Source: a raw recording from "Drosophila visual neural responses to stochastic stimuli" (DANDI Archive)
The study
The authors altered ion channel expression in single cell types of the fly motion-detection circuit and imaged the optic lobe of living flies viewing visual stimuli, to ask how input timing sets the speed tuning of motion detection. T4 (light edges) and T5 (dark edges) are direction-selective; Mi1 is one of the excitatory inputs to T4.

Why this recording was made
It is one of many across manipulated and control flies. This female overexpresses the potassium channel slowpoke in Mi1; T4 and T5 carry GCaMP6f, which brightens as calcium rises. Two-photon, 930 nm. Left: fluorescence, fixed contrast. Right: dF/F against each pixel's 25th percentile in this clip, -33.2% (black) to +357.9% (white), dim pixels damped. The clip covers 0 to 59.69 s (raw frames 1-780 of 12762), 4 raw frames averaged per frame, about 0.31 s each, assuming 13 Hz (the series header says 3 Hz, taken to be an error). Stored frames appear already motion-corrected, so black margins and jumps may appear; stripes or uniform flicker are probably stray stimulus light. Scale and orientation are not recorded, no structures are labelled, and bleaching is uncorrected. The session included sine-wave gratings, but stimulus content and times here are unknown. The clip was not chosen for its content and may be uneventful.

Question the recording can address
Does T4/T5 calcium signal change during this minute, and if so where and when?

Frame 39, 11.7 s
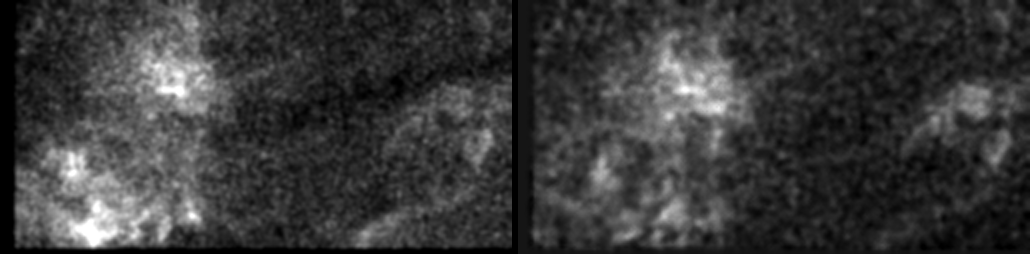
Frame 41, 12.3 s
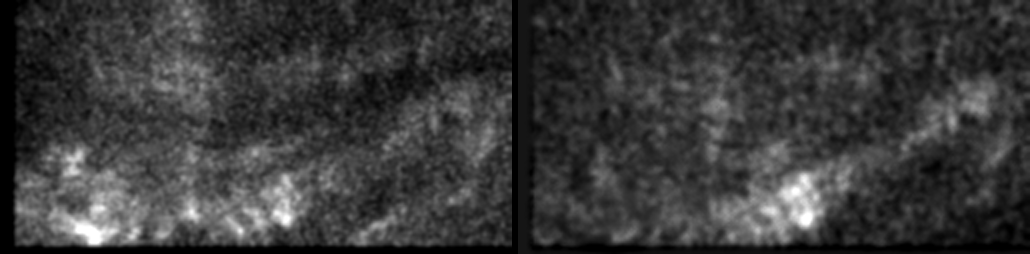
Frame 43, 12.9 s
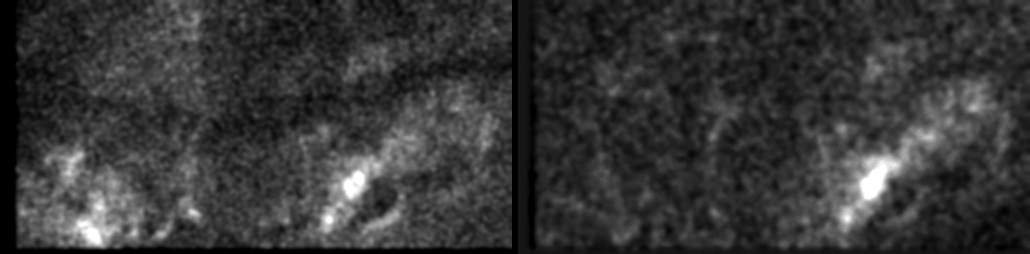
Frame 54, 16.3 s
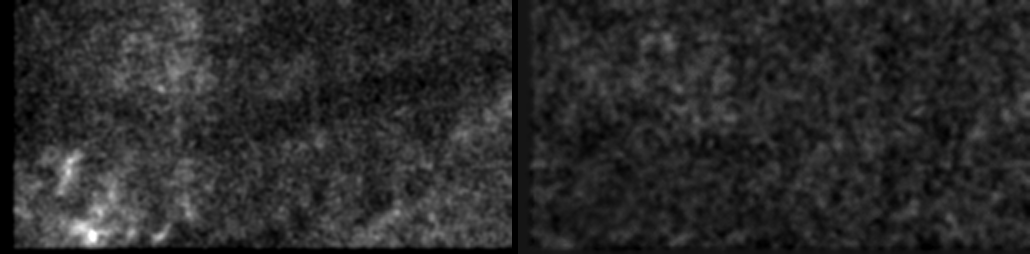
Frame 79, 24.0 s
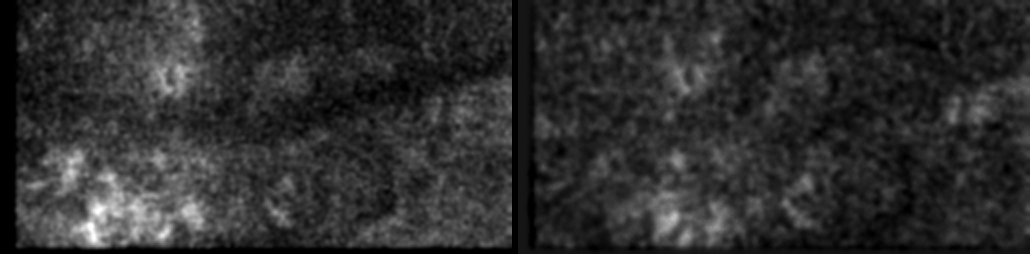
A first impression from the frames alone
Opposite sweep directions use two parallel, offset bands. Seen: the two sweeps toward the far end (about 11.4-13.8 and 23.4-25.5 s) run along a path farther from the dark gap. Both strandward sweeps (about 32.0-34.8 and 44.3-46.8 s) hug the gap border. The offset repeats in both pairs while the strands barely move. Known: T4/T5 terminals with opposite preferences lie in separate lobula plate layers. Inference: the bands are two such layers, so one plane would give an unlabelled direction map. Direction-specific drift of focus is the main alternative.

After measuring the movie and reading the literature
Opposite motion directions favour separate neural layers
In this fly's motion-detecting tissue, two waves of activity running one way were strongest in a deeper band and two running the other way in a shallower band about 20 pixels away, as expected from known layers that each prefer one direction, though the separation was not complete.

Three things that would settle this cannot be tested here: the stimulus direction, a layer marker and the later repeats. What follows is functional evidence from one minute.

T4 and T5 terminals fill the lobula plate, whose layers each prefer one motion direction. The first reader proposed that opposite calcium sweeps in this clip use two such layers. In 4 of 4 sweeps the favoured band matches the direction: two far-end sweeps peak 38 px from the dark gap, two strandward sweeps at 16 and 17.5 px, with peak time nearly linear along the strip.

The separation is a bias, not a switch. In each sweep the other band responds at roughly a third to a half of the favoured band, and the lower band's weak signal follows the strandward direction. At the far right the offset to the first strandward sweep vanishes.

Processing is unlikely to have made the bands. The offset is unchanged without registration. Frames 106-108 show both bands together, in raw fluorescence as well as dF/F; if displaced raw frames had been averaged, the strands would have blurred (matching 0.68-0.70 simulated against 0.90-0.91 real). Four-frame averaging smears along the sweep but does not create a depth offset (inference). The clip was an excerpt of the first 780 of 12762 raw frames, so consistency later is unknown, and two sweeps per direction is a small count.

Of five other flies, two repeat both direction and band, one in each genotype group. A third, a control, repeats the offset and strandward sweep, but its far-end direction could not be recovered. One jumps too much to judge and one shows nothing on this schedule. Registered offsets are 16-31 px across the four measurable flies. Timing agrees with the main movie beyond every tested circular shift in three of the five, which points to a shared stimulus sequence. Since two controls show the offset, the potassium channel manipulation is not needed for it.

The likely explanation is two lobula plate layers of opposite preference, probably layers 1 and 2. Direction-linked bands are seen; layer identity and the moving stimulus are inferred. A dendritic layer as one band remains possible, because the lower band weakly answers both directions.

The nearest paper opened, PMC8769539, already maps opposite tuning onto adjacent layers; PMC5047565 does so in one plane, and PMC5582866 states the layer order. Nothing biological is left as new. The source paper could not be opened, so whether it shows this is unknown. Practical value: three of the five other clips share a sequence with this one that may help assign layers without a stimulus log.

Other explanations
1. Focus or lateral drift, or averaging of displaced frames (about 2%). Tests run: registration keeps the offset in 4 flies (16-31 px, 16 of 16 pairings); bands coexist in frames 106-108; averaging a frame with a copy displaced 12-22 px would cut strand matching to 0.68-0.70, while the real frames score 0.90-0.91. A slow change of focal depth alone cannot be measured in one plane. 2. One band dendritic (medulla layer 10 or lobula layer 1) and one lobula plate (about 7%): dendrites of all subtypes mix and should answer both directions; the observed bias is against this, but the weak two-direction response of the lower band keeps it open. No marker to test it. 3. Bands set by stimulus polarity, elevation or other content rather than direction (about 2%): untestable without the stimulus log; needs the same confound in 4 of 4 sweeps. 4. Spontaneous waves (about 1%): opposed by shared timing in 3 of 5 other flies.

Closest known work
Nearest: PMC8769539 (passages opened). Same: two-photon GCaMP6f in T4/T5 terminals, moving ON and OFF edges, layers A and B tuned around front-to-back and back-to-front and mapped on the lobula plate. Differs: known stimuli, single units, several depths. PMC5047565 (passages opened): terminals in specific sublayers respond to four cardinal directions in one transverse plane; GCaMP5, gratings. PMC5582866 (passages opened): layer 1 front-to-back, 2 back-to-front, 3 up, 4 down, citing Maisak et al. 2013 (not opened; search did not return it). Left as new: no biology; only that this archive clip shows the map without its stimulus log.

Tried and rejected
A phase-correlation option failed and was replaced by brute-force correlation. Far-end direction fits failed in rec_15983351 (A1 r 0.28; A2 r -0.77, the opposite sign), so it is not a full repeat. The unregistered offsets in a check include reversed blocks: rec_15983037 (-20, -38 px) and rec_15982636 (-17, -7.5 px), with as few as 75% of columns in the expected order; after registration 81-100% are, but remaining columns still oppose. Lower-band means in a check are undefined where the strip leaves the frame; a check uses x 105-215. Quiet-window indices are unstable near zero signal and not used. My first report called the observation fully supportive of the interpretation and put spontaneous waves under 1%; both are now softened.

